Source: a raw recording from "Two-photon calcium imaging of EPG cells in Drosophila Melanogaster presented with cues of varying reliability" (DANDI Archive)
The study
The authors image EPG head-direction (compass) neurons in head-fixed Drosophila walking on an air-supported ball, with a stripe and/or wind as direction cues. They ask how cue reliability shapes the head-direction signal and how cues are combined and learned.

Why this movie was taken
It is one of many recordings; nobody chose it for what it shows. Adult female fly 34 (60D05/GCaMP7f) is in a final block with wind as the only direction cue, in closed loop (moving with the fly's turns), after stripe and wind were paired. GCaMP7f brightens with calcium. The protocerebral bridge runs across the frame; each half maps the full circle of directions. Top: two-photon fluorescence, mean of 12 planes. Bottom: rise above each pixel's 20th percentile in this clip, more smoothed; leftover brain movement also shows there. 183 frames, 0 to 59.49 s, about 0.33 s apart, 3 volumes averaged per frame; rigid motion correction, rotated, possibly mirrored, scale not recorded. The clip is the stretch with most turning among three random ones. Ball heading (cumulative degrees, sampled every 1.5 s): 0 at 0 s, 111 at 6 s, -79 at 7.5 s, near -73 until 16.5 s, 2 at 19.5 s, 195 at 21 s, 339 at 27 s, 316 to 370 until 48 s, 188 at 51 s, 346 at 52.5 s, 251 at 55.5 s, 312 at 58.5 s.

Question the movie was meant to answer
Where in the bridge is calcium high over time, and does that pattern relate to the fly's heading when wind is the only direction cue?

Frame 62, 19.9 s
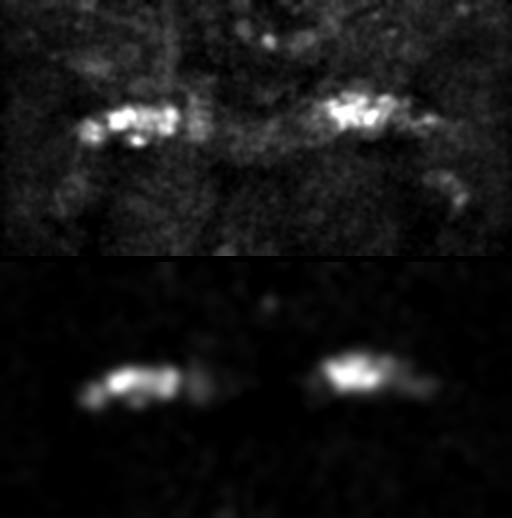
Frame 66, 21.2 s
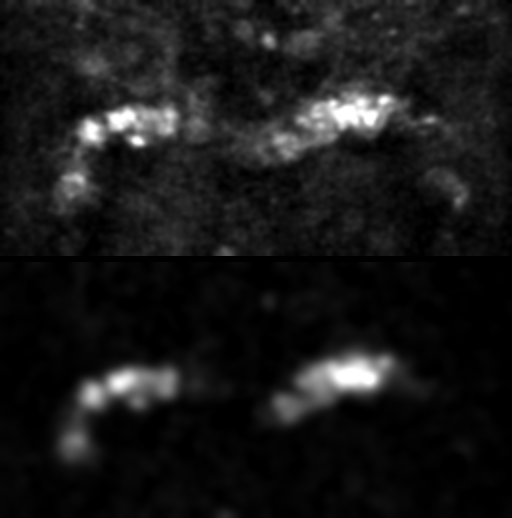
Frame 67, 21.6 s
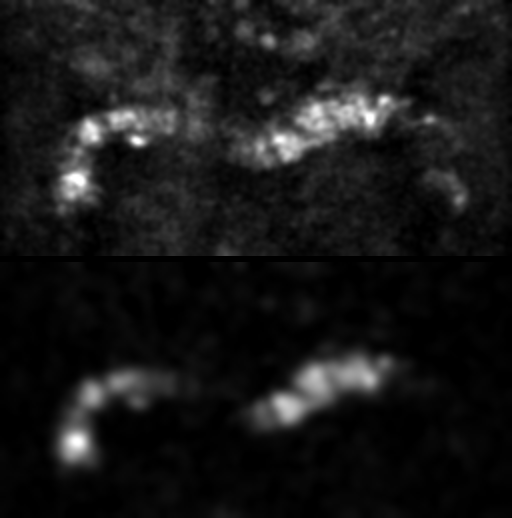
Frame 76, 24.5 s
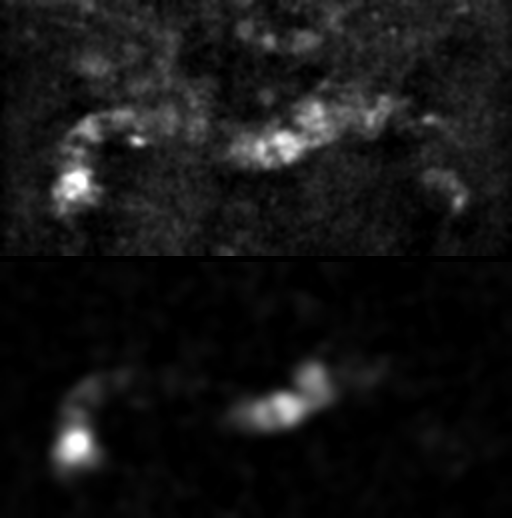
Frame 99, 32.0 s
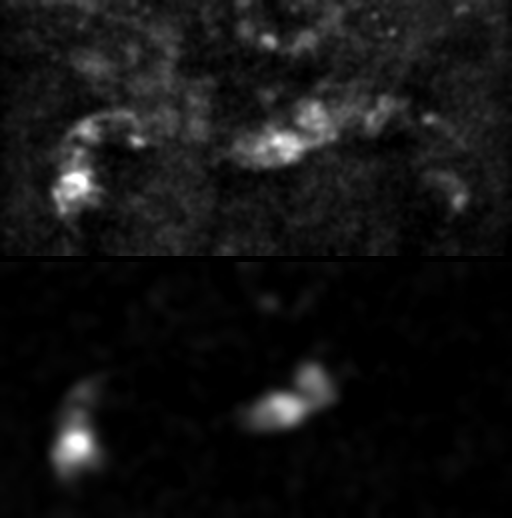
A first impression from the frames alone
The compass loses more than half of a fast, near-full turn and keeps the resulting offset. Seen: while heading rises from 2° (19.5 s) to about 246° (22.5 s), both copies of the EPG bump advance only about 110°. They then stay about 130° from the starting place, although heading has returned to near 340°. Known: PEN neurons rotate the bump, and ring neurons can re-anchor it to a cue. Inference: self-motion drive probably saturates above some turning speed, and wind does not correct the error within many seconds. Small turns in the clip are followed at about 70%, so the loss looks nonlinear rather than a fixed low gain. Heading samples every 1.5 s and GCaMP7f lag limit precision.

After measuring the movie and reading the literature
One fly's compass signal moves too little
While one fly turned about 244 degrees in three seconds, its brain compass signal moved only about half as far and kept the new mismatch for at least 20 seconds, but the same fly's signal also moved too little in a recording labelled as having a visual stripe, so the clip does not show a failure special to wind or to fast turns.

Compass (EPG) neurons form two copies of an activity bump in the bridge. The tests needed for the reader's explanation come first. Raw ball video, continuous heading, wind-motor position and unaveraged volumes are not available, so a ball fault and a speed ceiling cannot be settled. The speed test that I could run came out weak.

What is seen, in one turn of one movie: heading rises 244 deg in 3 s while the bump moves about 90-125 deg, alike in both bridge halves and with two decoders. Between still plateaus, heading changes by 414 deg and the bump by about 215. The same headings then have bump positions 160 deg apart, and the offset holds from 26 to 45 s. Averaging three volumes could not hide a full extra rotation, because intermediate frames progress smoothly. Excerpting matters: the clip was chosen for much turning, so large errors are more likely to be caught.

The control that matters is the same fly's stripe-labelled movie. It under-rotates too (slope 0.32 versus 0.37), so the effect is not specific to wind. Three other flies have slopes of 1.02-1.19, but only two of five other movies (flies 43 and 30) track cleanly. Fly 40's plateau gains are 0.49, 1.32 and -0.14, and fly 37 decodes poorly with slope 0.55. Poor tracking is thus clearest in fly 34, not proved unique to it.

Saturation at high speed is not demonstrated. Pooled small steps exceed large ones (0.54 versus 0.30), but the result weakens or vanishes with other cuts and lags, and a simulated gain-1 bump with calcium lag alone shows part of it. The slow tail of this turn is as short as its fast part (0.59 versus 0.53). Fly 43 tracks well with the same peak bump speed. Simulated lag of up to 1 s does not explain the low overall gain.

Going against a fixed low gain, two of seven plateau turns of fly 34 were followed at near full size. Ball-tracking jumps remain open at about 25%.

The nearest paper opened, PMC11537979, treats fly-to-fly variation in integration gain as established, and the source paper reports individual differences in offset stability with wind and visual cues. PMC5440168 measures per-turn bump change and models a velocity ceiling. What is left is a clear single-turn example with a wind cue on. Committed reading, inferred: poor tracking in one fly, about 50% likely; mechanism untested.

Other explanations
1. Self-motion drive saturates at high speed (the reader's inference). For: pooled over fly 34's two movies, small steps 0.54 (n=28), large 0.30 (n=11), difference CI 0.07-0.41, robust to leaving out any one large step. Against: the difference depends on the cut and lag (CI includes 0 at a 100-deg cut for every lag tried, and at lags of 0.6 s or more for an 80-deg cut), and filtering a gain-1 bump alone gives differences up to 0.18. The slow tail is equally short (0.59 versus 0.53) and an 83-deg plateau turn has 0.49. Fly 30 followed -110 deg with -137. Fly 34's peak bump speed (74 deg/s over 1 s) is like fly 43's (73), which tracks well. Probability about 0.12 as the main cause.
2. Ball record overstates rotation in fly 34 (FicTrac calibration or tracking jumps). For: mismatch in both movies, abrupt heading reversals. Against: two near-full-gain turns argue against a fixed scale error, not against jumps. Needs raw ball video; not testable here. Probability about 0.25.
3. Wind tube lagged or stalled. Paper: about 0.4 s for 120 deg, near 300 deg/s, against a mean of 129 deg/s; peak speed and motor position unavailable. Cannot explain the stripe-labelled movie. Probability about 0.05.
4. Hidden wrap, motion, decoding or unwrapping error. Smooth path, two halves and two decoders agree; a 360-deg error leaves the circular offset unchanged. Probability below 0.05.

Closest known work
- PMC11537979 (passages opened): nearest. It corrects for fly-to-fly variability in the gain of angular integration and says this was seen in earlier studies. Differs: darkness, ellipsoid body imaging.
- PMC12321575 (parts opened; source paper): same data, individually variable offset stability with wind and visual cues. Differs: block-level circular variance, not single turns.
- PMC5440168 (passages opened): EPG bump change versus heading change per turn in darkness (Fig. 11 supplement 1), drift in darkness, and a model whose bump velocity saturates (Fig. 10E). Differs: no wind.
- PMC9286743 (passages opened): gain-1 path-integration model; cites a flat gain curve below 60 deg/s in fly data.
- PMC4704792 was not in the open collection, not read. PMC12724720: search opening only.
Left as new: one single-turn example in which the offset shifts by about half a circle with a wind cue on. This is an example, not a new kind of result.

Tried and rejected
- Hidden wrap, motion, saturation, one-half error, normalisation: each too small or not seen.
- A stable uneven wind-to-bump map: rejected, one heading has two bump places 160 deg apart.
- Wind-specific failure: not supported; the stripe-labelled movie of the same fly also under-rotates.
- Calcium lag and frame averaging as the whole cause: simulated, not enough for the low gain, but they do produce part of the small-versus-large difference.
- Bump sign: in fly 34 the fixed-offset score slightly prefers the opposite sign (0.37 versus 0.28; 0.45 versus 0.24). I kept the sign given by step correlations (0.85 and 0.66) and the visible motion. The low scores show how unstable its offset is.
- My first draft omitted fly 40's erratic plateau gains and called other flies simply 1.0-1.2; corrected here.

